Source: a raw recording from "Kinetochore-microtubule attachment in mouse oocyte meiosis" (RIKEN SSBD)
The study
The authors ask how the stability of kinetochore-microtubule attachments is regulated in space and time during meiosis I in mouse oocytes, including the roles of Aurora B/C kinases and of kinetochore phosphorylation.

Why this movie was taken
It is one of a set of recordings of oocytes expressing an H2B-tagged FRET sensor of Aurora B/C activity, apparently made to follow that activity at chromatin over time and with AZD1152, an Aurora kinase inhibitor. The archive says 500 nM AZD1152 was added 1.5 h after nuclear envelope breakdown, but the frame of addition is not recorded, and this oocyte may be an untreated control. Left: fluorescence, maximum projection of 5 confocal planes 5 µm apart; green is the donor channel, magenta the acceptor, scaled separately, so hue is not a calibrated ratio. Right: transmitted light, middle plane. 47 frames, about 5.03 min apart, 0 to 231.3 min; 30 µm field, 0.119 µm per pixel. The stage at the first frame is not recorded. Images are smoothed, contrast is fixed, bleaching is uncorrected, and whole-field jumps are probably re-centring.

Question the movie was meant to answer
Does the sensor signal on the chromosomes change during the recording, and how do the chromosomes' arrangement and shape change?

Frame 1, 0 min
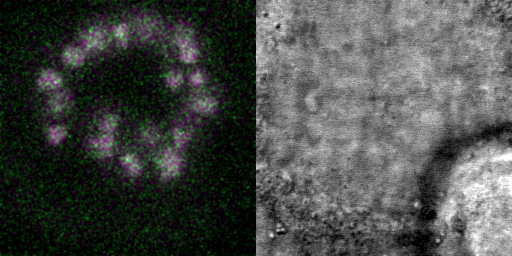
This is a mouse oocyte in meiosis I, carrying its chromosomes as 20 bivalents, homologous pairs held together by crossovers and cohesion. After nuclear envelope breakdown, microtubules form around the chromosomes and organise into a bipolar spindle without centrioles. Kinetochores initially make many unstable or incorrect attachments. Aurora B/C phosphorylates kinetochore proteins to destabilise these, and in other studies attachments become more stable over hours as bivalents come under tension and align. The H2B-tagged sensor places a kinase substrate on chromatin, where the balance of Aurora B/C and phosphatase activity alters FRET between donor and acceptor. The experiment asks whether that balance changes with time, or with AZD1152 if this oocyte received it.

Here the chromosomes are condensed but not yet aligned. Well over a dozen separate sensor-labelled clumps, some probably overlapping bivalents, form an uneven ring about 20 µm across around a chromatin-poor centre, within cytoplasm that looks smoother than the granular region beyond. This fits early prometaphase, with chromosomes either still near the former nuclear periphery or pushed to the surface of a growing microtubule mass; microtubules are unlabelled, so I cannot distinguish these. Both fluorophores mark every clump, giving a starting point but not an absolute kinase activity.

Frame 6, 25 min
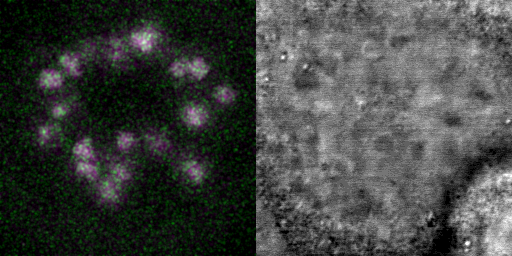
The bivalents are still being moved and redistributed, but they have not begun to gather into a metaphase plate. The chromatin ring has kept its empty centre and widened slightly, to about 23 µm. On one flank a bivalent, or a small cluster, has worked its way outward past its neighbours, and a gap has opened where the ring's lower side has split into separate groups. Order along the opposite flank changed little, so these are mostly local shifts of a few micrometres over 25 minutes.

A hollow that persists while chromosomes rearrange around it leans toward a microtubule mass carrying them on its surface. In other studies of mouse oocytes, bivalents form such a belt around the spindle before congressing. Short-lived lateral or unstable kinetochore attachments, together with chromosome-arm motors, probably drive the jostling, but neither is labelled.

Donor and acceptor stay together on every clump, with no shift between them beyond frame-to-frame noise, so no change in Aurora B/C activity is evident yet.

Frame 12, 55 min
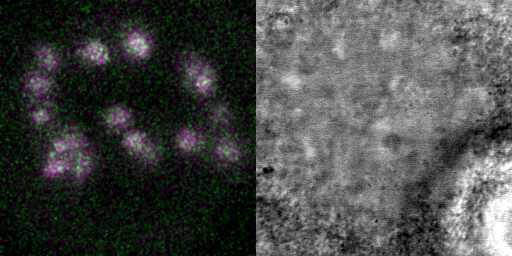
The oocyte is still in prometaphase: its bivalents are regrouping around the hollow rather than congressing. From 25 to 45 min the ring flattened, its short dimension shrinking from about 21 to 17 µm while its length stayed near 23–25 µm, and the ragged lower flank drew into a rough row. That could reflect a microtubule ball starting to elongate, or only a turn of the whole assembly. By 55 min bivalents from the adjoining flank had packed against those at one lower corner, while a neighbouring pair or trio shifted a few micrometres toward the hollow. In a projection these may be sliding over the microtubule surface rather than entering it.

The fewer distinct clumps probably reflect overlap and clustering, not chromosome loss. Such movement suggests that kinetochores do not yet hold stable, tension-bearing attachments, though no attachment is visible here. Acceptor signal has crept up relative to donor, by roughly 8% since the start. This could mean that the balance of Aurora B/C and phosphatase on chromatin is drifting, but slow acceptor maturation or an instrumental drift could look the same, so I cannot assign a change in kinase activity.

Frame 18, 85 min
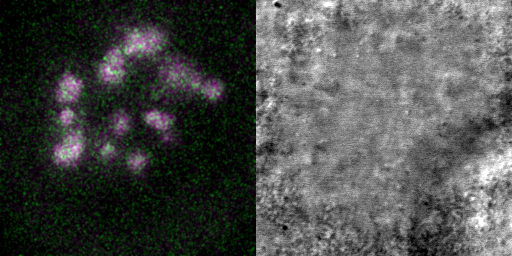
The bivalents have begun to occupy and cross the formerly empty centre, and the whole group has drawn together, but no metaphase plate has formed. From 55 to 70 min one bivalent left the lower flank and travelled about 6 µm across the hollow toward the upper group. After 70 min, a small cluster from one end of the ring moved inward too, while the group's long dimension fell from about 25 to 20 µm.

In a projection these bivalents could be inside the microtubule mass or sliding over its near or far face. Their independent paths argue against rotation alone and probably reflect motor-driven transport with attachments still being exchanged. The shortening weakens my earlier suggestion that flattening marked lasting spindle elongation; an oblique turn could contribute to both changes.

Donor and acceptor still mark the same clumps without a sustained shift, so Aurora B/C activity shows no evident change during this regrouping.

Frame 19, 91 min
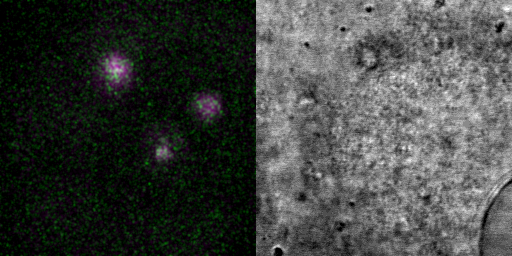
The chromosomes almost certainly have not changed as abruptly as the frames suggest: the oocyte, or the depth being sampled, has shifted. Only three sensor-labelled clumps remain, each probably one or a few bivalents, where about a dozen lay five minutes earlier. The smooth cytoplasm around the chromosomes has also been replaced by different granular material and part of a sharply rimmed smooth body, perhaps an injection oil droplet or the cell edge. Condensed bivalents do not dissolve or merge that fast without leaving a bright mass, so most are probably outside the 20 µm depth sampled. The three clumps, blurred and haloed, may belong to one edge of the assembly.

Handling during drug addition could displace an oocyte like this, but so could drift or a focus change, so this does not show that AZD1152 was given. Both fluorophores persist on all three clumps, but with different chromatin in view, neither congression nor a change in Aurora B/C activity can be judged across this step.

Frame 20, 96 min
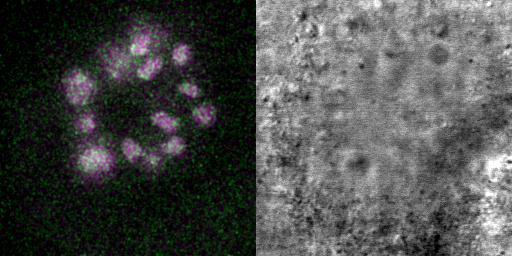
The bivalents are still in prometaphase, arranged around a hollow rather than aligned on a plate. About a dozen sensor-labelled clumps are back within the sampled depth, in an uneven ring about 18 µm across, and smooth cytoplasm again surrounds them. Chromosomes could not disperse and reassemble this way in five minutes, so their return supports displacement or refocusing at 91 min rather than any loss of chromatin.

The centre is largely open again, with one bivalent just inside its edge. This favours the earlier crossing bivalents having moved over the near or far face of a microtubule mass, although the oocyte may also have turned, so I cannot match individual bivalents across the gap. Several resolve as compact ovals 2–3 µm long, probably single bivalents, pointing in different directions, as expected without a shared spindle axis of tension.

Both fluorophores mark every clump without a clear uniform shift, so a change in Aurora B/C activity is still not evident.

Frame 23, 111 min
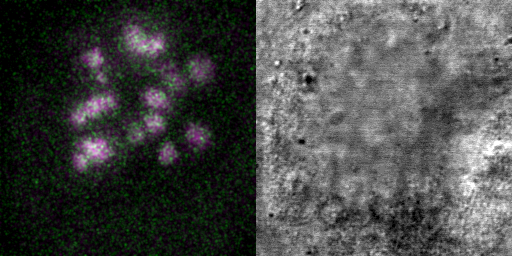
The bivalents are still in prometaphase and have again moved onto or across the hollow, with no plate forming. At 101 min they largely kept their ring, with the upper group drawn into a diffuse arc. By 106 min that arc and the adjoining flank had broken into separate clumps, some displaced inward. By 111 min two compact clumps, probably single bivalents, lie close together in the middle, and a row about 6 µm long, probably two or more bivalents, reaches in from one flank. The assembly still spans about 17 µm, so the bivalents are rearranging within it more than gathering together.

Neighbours move along different paths, as expected if motors and briefly held kinetochore attachments act on each bivalent separately, although some tilting may contribute. Several clumps fade and sharpen again, probably as they pass between the widely spaced planes. Both fluorophores vary together, so no change in Aurora B/C activity is evident.

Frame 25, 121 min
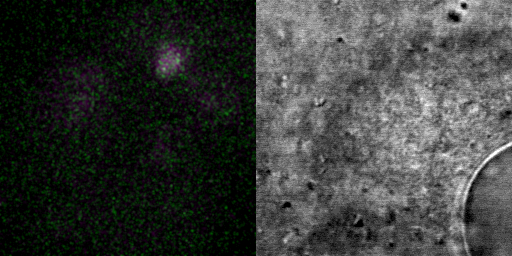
The bivalents were still rearranging in prometaphase until 116 min; by 121 min the assembly had almost entirely left the sampled depth, as at 91 min. In the five minutes to 116 min, the row reaching in from one flank separated into two clumps about 5 µm apart, and the central pair, stacked one above the other, came to lie nearly side by side. The assembly kept its span of about 17 µm, so bivalents are still moving individually, with no plate.

At 121 min one blurred clump remains, probably one or a few bivalents at the edge of the assembly. Faint haze roughly where its flanks lay is probably out-of-focus light, so the shift is mainly in depth. The granular cytoplasm and sharply rimmed body are back too. This recurrence makes drug handling a weaker explanation for 91 min and favours repeated drift or focusing error. The dimming is not evidence of altered Aurora B/C activity.

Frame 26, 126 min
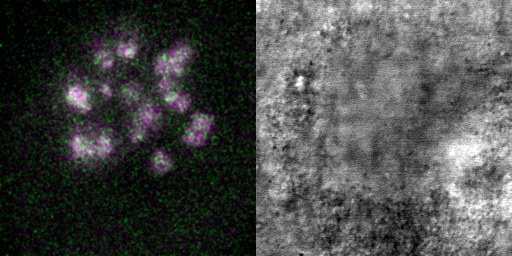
The bivalents are still in prometaphase, spread through the microtubule mass or over its surface, with no plate. About a dozen sensor-labelled clumps are back within the sampled depth, and smooth cytoplasm again surrounds them. The one clump visible at 121 min lies almost exactly where a paired clump on the upper flank now sits, and the strongest earlier haze matches a bright clump on the opposite flank. This supports a shift mainly in depth, with the chromosomes themselves staying in place.

The assembly still spans about 17 µm, as at 116 min, but its middle is no longer open: an elongated clump about 5 µm long, probably two overlapping bivalents, and fainter ones beside it lie across it. Clumps point in varied directions, so the bivalents share no obvious axis of tension, and many attachments are probably still unstable. Both fluorophores have returned together on every clump, with no evident change in Aurora B/C activity.

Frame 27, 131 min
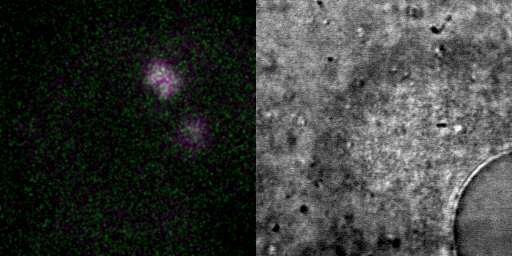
The bivalents have probably not dispersed: for the third time, most of the assembly has left the sampled depth, as at 91 and 121 min. Only two sensor-labelled clumps remain, one bright and one faint, each probably one or a few bivalents. Both lie within about 1–2 µm of clumps seen on the same flank at 126 min, so that side of the assembly may extend furthest into the depth now sampled, although with so few clumps the match is tentative.

Granular cytoplasm has again replaced the smooth region around the chromosomes. The sharply rimmed smooth body bulges into that cytoplasm, whereas the oocyte's own edge would curve the other way. This favours an injected oil droplet, or possibly a vacuole, over the cell edge I suggested earlier.

Both fluorophores persist on the two clumps, but with most chromatin out of view, neither alignment nor Aurora B/C activity can be judged at this time point.

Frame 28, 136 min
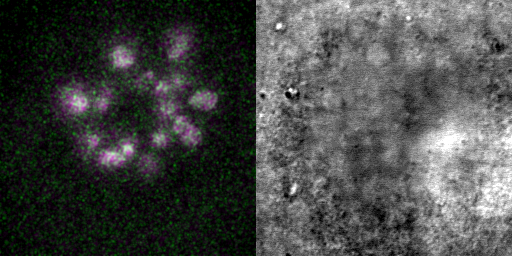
The bivalents remain in prometaphase, ringed around an off-centre hollow about 5 µm wide. About a dozen sensor-labelled clumps are back within the sampled depth, and the assembly still spans about 17–18 µm, so the near-disappearance at 131 min was again a sampling shift. The sharply rimmed body has given way to a diffuse bright patch in roughly the same place, probably the same droplet or vacuole, now out of focus and bending the light.

Since 126 min, the elongated clump across the middle has gone and a chain of small clumps borders one side of the hollow. Those bivalents have probably slid over or through the microtubule mass, although a tilt could also reopen the view. Outlying bivalents on several sides show that they still lack a common plate, and probably lasting balanced tension.

Both fluorophores have returned together on all clumps, with no evident change in Aurora B/C activity.

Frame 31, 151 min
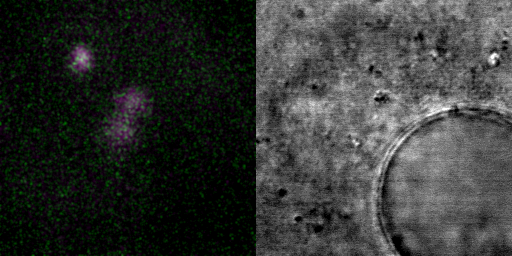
The bivalents were still exchanging neighbours around the hollow until 146 min, with no plate forming; at 151 min most of them were again outside the sampled depth. By 141 min the chain beside the hollow had broken into separate clumps. By 146 min those on the upper flank had lined up into a row about 6 µm long, probably two or three bivalents. Outliers stayed outside the ring, and the oval ones pointed in different directions, so there is still no sign of a shared axis of tension. The assembly spanned about 18–19 µm, so it was not gathering.

At 151 min the brightest of three remaining clumps matches the upper flank, but two faint ones lie where the hollow was. If sideways drift was small, these bivalents sit on a near or far face of the microtubule mass, as a shell would predict. The sharply rimmed body, about 20 µm across, fits an injected oil droplet.

Both fluorophores varied together through 146 min, so Aurora B/C activity shows no evident change; 151 min cannot be judged.

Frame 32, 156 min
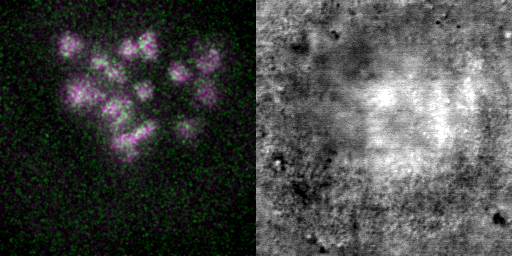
The bivalents are still in prometaphase at 156 min, scattered in an irregular belt with no plate. About a dozen sensor-labelled clumps are back within the sampled depth, over an area roughly 19 by 15 µm, so the loss at 151 min was again a sampling shift. The assembly has not contracted since 146 min. One compact clump, probably a single bivalent, sits inside the belt, with a chromatin-poor gap beside it. A loose chain of clumps runs down one flank, ending in an oblique rod that points along no axis shared with its neighbours. That fits attachments still being exchanged without common bipolar tension.

The three clumps at 151 min each have a counterpart within about 2 µm, and the two faint ones now match the flank rather than a hollow. This weakens my use of them as evidence for a shell; drift or movement could explain their position.

Donor and acceptor returned together on every clump, so no change in Aurora B/C activity is evident.

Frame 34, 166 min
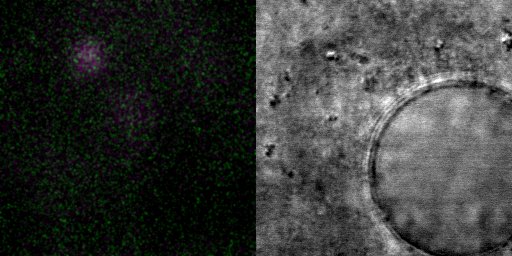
The bivalents remained in prometaphase through 161 min, with movement mainly on the upper flank and still no plate; at 166 min most had left the sampled depth for the fifth time. By 161 min the upper pair of clumps had separated, with one, probably a bivalent, drawn about 2–3 µm inward. Clumps on the opposite flank and the oblique rod largely kept their arrangement. The assembly still measured about 19 by 15 µm, so it was not gathering. Such local movement while neighbours stay put fits motors and short-lived attachments acting on individual bivalents, though slight tilting may contribute.

At 166 min one blurred clump lies about 2–3 µm from the outlying upper-flank clump, with a faint haze below it. The droplet-like body has returned, again pointing to a sampling shift rather than chromatin loss.

Donor and acceptor stayed together through 161 min, with no evident Aurora B/C change. The remaining clump now shows mainly acceptor, but its donor is close to background, so this does not show a FRET change.

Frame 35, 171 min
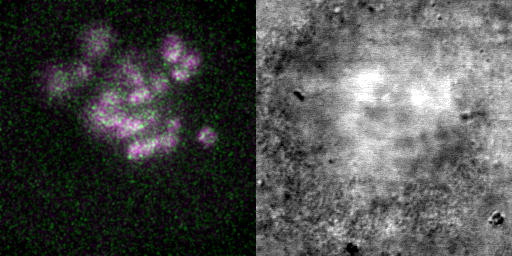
The bivalents are still in prometaphase, with most chromatin now massed across the middle of the assembly but no plate. At 171 min well over a dozen sensor-labelled clumps are back within the sampled depth, so the loss at 166 min was again a sampling shift. They cover about 20 by 16 µm, no tighter than at 161 min. Several clumps join into a curved band, with a separate row about 5–6 µm long beside it. A trio, a few blurred clumps and one compact oval, probably a single bivalent, remain well outside. That suggests congression is incomplete and attachments are still being corrected, though tilt could overlay the near and far sides.

The clump left at 166 min lies about 2 µm from those blurred outliers, suggesting that they sit at one depth extreme of the assembly.

Donor has returned alongside acceptor on every clump, in its earlier proportion. Chromatin left at the edge of the sampled depth looked acceptor-rich at 91, 131 and 151 min too, so the remnant's bias probably came from depth and weak signal rather than from kinase activity.

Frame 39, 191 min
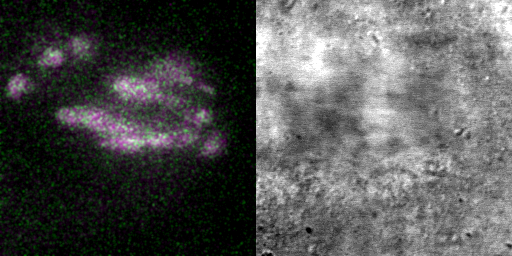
The bivalents have changed from scattered clumps into long bands sharing one direction, the first sign of common order, though not yet a convincing metaphase plate. At 176 min the central mass still formed a compact loop about 11–12 µm across. The change came mainly after 181 min: the lower flank drew out into a nearly continuous band about 16 µm long, and the outlying trio moved inward to join an upper row. By 191 min the band had reached the lone bivalent beyond its end. Three compact clumps remain outside the other end, so the whole assembly now spans about 25 µm.

Those outliers stayed round, so motion blur cannot explain the bands. An elongating spindle may be pulling bivalents along its axis, or a chromosome belt may have tilted toward edge-on, its near and far sides forming the two bands. The bands are linked by clumps at one end and separated by a narrow gap, so this is not clear anaphase.

Donor and acceptor remain together, with no evident change in Aurora B/C activity.

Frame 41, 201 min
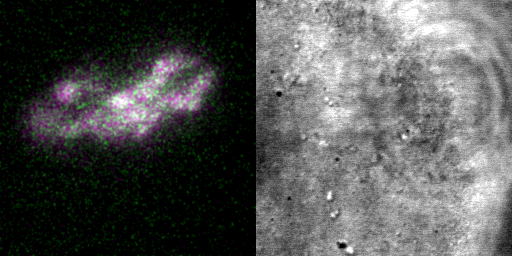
The bivalents have drawn together into a single oblique belt, but it does not look like a true metaphase plate. By 196 min the outlying bivalents lay closer to the bands, and the lone one at the opposite end had apparently joined the loop there. By 201 min the two bands had met in the middle. The assembly is now about 23 µm long and 5–8 µm wide, against about 11 µm across the bands at 191 min. Gaps persist at both ends, and one compact clump, probably a bivalent, still stands apart.

The strands run along the belt rather than across it, and one end points at the cortex, where a curved contour has come into view just beyond the chromatin. Bivalents strung along a spindle whose pole is nearing the cortex would look like this, although a belt seen edge-on with its spindle axis across it is still possible. In other mouse oocytes the cortex protrudes over the spindle only after anaphase begins [PMC6168559]. If this contour is an early bulge, the oocyte may be leaving meiosis I with its bivalents unaligned.

Donor and acceptor remain together. The brighter middle probably reflects overlapping chromatin, not altered Aurora B/C activity.

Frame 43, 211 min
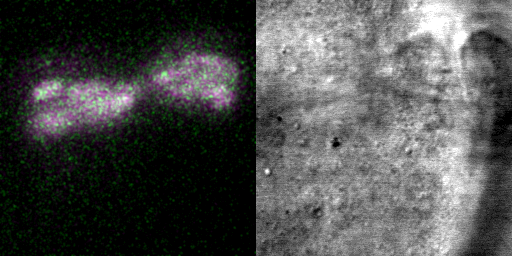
The chromosomes have probably begun to separate into two groups, so this now looks like an irregular anaphase I rather than congression. By 206 min the belt had pinched to a narrow waist, with chromatin splayed into forks on either side. By 211 min the waist had stayed in place but thinned to about a third of the masses' brightness, leaving two masses about 13 and 10 µm long, still joined. The assembly is only about 25 µm long, so it parted mainly by clearing its middle. A spindle axis along its length fits this better than a crosswise one. Diffuse, forked masses are unlike tidy anaphase sets, so homologs may be segregating poorly, or a belt may have twisted.

The cortex had already domed around the outer chromatin at 206 min, and by 211 min it formed a cleft over the outer mass, several micrometres beyond the waist. This is probably early polar-body extrusion. In other mouse oocytes such protrusion follows the inactivation of Cdk1 that accompanies anaphase, and can occur even when homologs fail to part [PMC6168559], so the oocyte is probably exiting meiosis I.

Donor and acceptor mark both masses, but acceptor is now several percent lower relative to donor than during prometaphase. A change in the kinase–phosphatase balance could cause this, as could denser chromatin.

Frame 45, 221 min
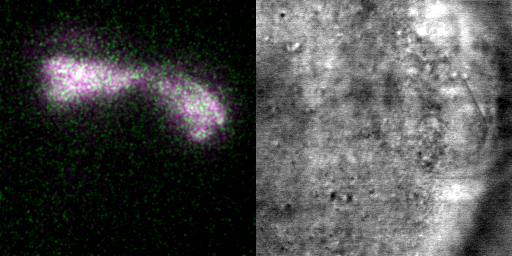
The oocyte has not completed separation: its two chromosome masses stay joined by a chromatin bridge, so anaphase I has probably stalled or is proceeding badly. The waist has never cleared. Its signal rose a little from 211 to 216 min and then held, and by 221 min it is a continuous strand about 2 µm wide at its narrowest. The centres of the masses remain about 13–14 µm apart. Meanwhile the inner mass's fork has closed into one tapering wedge, and the outer mass has swung several micrometres along the cortex, bending the assembly. Lagging or unresolved homologs stretched between the poles would explain the bridge, though a twisted belt tilting into view remains possible.

The cortex now forms a rounded dome around much of the outer mass, replacing the deep cleft over it. This fits polar-body extrusion better than before, but no furrow has visibly crossed the waist.

Donor and acceptor remain together along both masses and the bridge. The slightly lower acceptor share seen at 211 min persists without a further shift, so it adds no firm evidence about Aurora B/C activity.

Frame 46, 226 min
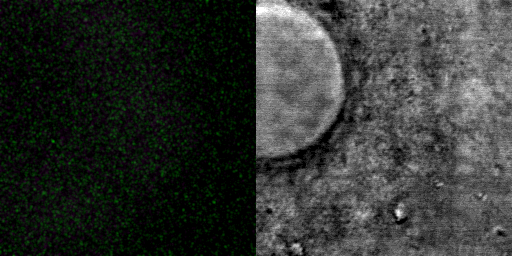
The chromosomes have almost certainly not dissolved or left the oocyte: for the sixth time, the assembly has dropped out of the sampled depth. Two condensed masses and their bridge could not disappear within five minutes without leaving some chromatin signal, and the droplet-like body, about 18 µm across, is back amid granular cytoplasm, as in the earlier losses. The domed cortex is also out of view, with cytoplasm filling its place, so the section probably lies where the oocyte is wider, or has moved sideways.

Unlike before, no distinct sensor-labelled clump remains, only a very faint acceptor haze. The chromosomes may now span less depth than the scattered prometaphase bivalents, some of which usually stayed in range, but a larger focus shift would look the same.

Whether the bridge has resolved or a polar body has formed cannot be judged here, and the lost signal says nothing about Aurora B/C activity.

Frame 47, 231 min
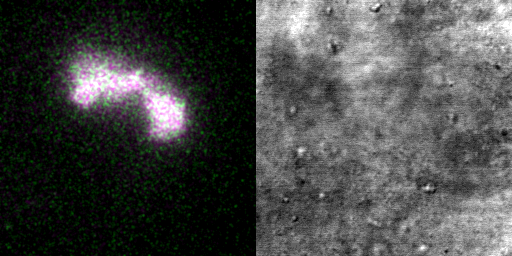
The oocyte ends the recording with its chromosomes still in one connected, bent body, so no completed anaphase I is visible. Sensor-labelled chromatin is back within the sampled depth, confirming that the loss at 226 min was a sampling shift. Two masses remain, but their centres lie only about 8 µm apart, against 13–14 µm at 221 min, and the thin bridge is now a broader neck about three-quarters as bright as the masses.

The likeliest reading is a failed anaphase I that has partly collapsed back. In other studies, mouse oocytes with Aurora B/C inhibited begin to extrude a polar body, fail cytokinesis and then retract it [PMC3937256]. That sequence would bring the masses together again, though this oocyte's treatment is not recorded. A belt that has tilted and looks shorter in projection remains possible, because the blurred outlines hide individual bivalents.

Neither the domed cortex nor a furrow is visible, only granular cytoplasm. The bulge may have regressed or may lie outside this section, so neither extrusion nor retraction is confirmed.

Donor and acceptor have returned together along the whole body, without a clear regional difference. Acceptor relative to donor stays below its prometaphase level, but only a calibrated ratio could tie that to Aurora B/C activity.

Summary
In meiosis I the oocyte must bring its 20 bivalents onto a bipolar spindle, while Aurora B/C destabilises incorrect kinetochore attachments until tension stabilises the correct ones. At 0 min the condensed bivalents formed a ring about 20 µm across, probably on the surface of an unlabelled microtubule mass. Until about 176 min they moved individually, crossing or bordering the hollow, and formed no plate. Between 181 and 191 min they joined into long bands sharing one direction, and by 201 min these had met in an oblique belt 5–8 µm wide pointing at the cortex. From 206 min the belt pinched into two masses, about 13–14 µm apart from 211 to 221 min and joined by a chromatin bridge throughout. A curved cortical contour came into view by 201 min and was a clear dome over the outer mass from 206 min. By 231 min the masses lay only about 8 µm apart, joined by a broad neck. This was probably a failed anaphase I that partly collapsed, although tilt of a twisted belt is not excluded. The repeated disappearances of chromatin were sampling shifts.

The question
The movie answers this partly. Chromosome arrangement clearly changed, from a ring (0, 96 and 136 min), through aligned bands and a belt (191–201 min), to a pinched, then bent but connected body (206–231 min). Individual bivalents stayed compact and variously oriented until about 176 min; afterwards most merged into continuous chromatin. Whether any homologs truly segregated is unresolved.

The sensor signal changed modestly. Acceptor relative to donor rose by roughly 8% over the first hour, held until about 165 min, then fell back by a similar amount as the chromatin gathered and pinched. Three companion oocytes showed the same early rise and lower values late, and no abrupt step stands out as drug addition. The kinase–phosphatase balance may have shifted, but the way this sensor's ratio responds is not given here. Acceptor maturation, instrument drift or chromatin density could contribute. Both fluorophores look brighter at 231 min, probably because chromatin is denser. Without a calibrated ratio, bleaching correction and a known treatment, the size of any Aurora B/C change and any AZD1152 effect remain untested.

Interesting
First, the chromosomes apparently began separating without a convincing metaphase plate, then drew closer again. In other studies Aurora B/C inhibition lets mouse oocytes bypass the spindle checkpoint [PMC3937256], so this oocyte was probably treated, but weak checkpoint control or unresolved homologs could also explain it. My confidence is moderate, because tilt remains possible. Volumetric imaging of kinetochores, microtubules and securin, with and without AZD1152, would test it.

Second, the cortical dome formed around one chromatin mass but was absent from the final section. Protrusion normally follows Cdk1 inactivation at anaphase and, to be sustained, needs an intact spindle [PMC6168559], so the dome is good evidence of exit from meiosis I. With Aurora B/C inhibited, oocytes begin extruding polar bodies and then retract them [PMC3937256]. One companion oocyte formed a polar body joined by a chromatin bridge, then brought its two masses back together with no polar body in view. I am fairly sure of the bulge here, but not of its regression. Whole-oocyte imaging of actin and the cortex would show its fate.

Third, scattered bivalents gained shared order within roughly 15 minutes after nearly three hours of rearrangement. Since pinching and a cortical dome followed within 20 minutes, this may mark the start of meiotic exit, with bivalents drawn along the spindle, rather than a gain in attachment stability. Reorientation may exaggerate the speed. I am moderately confident of the reordering, less so of its cause. Tracking kinetochore pairs alongside spindle poles and a cyclin B1 reporter would separate these.

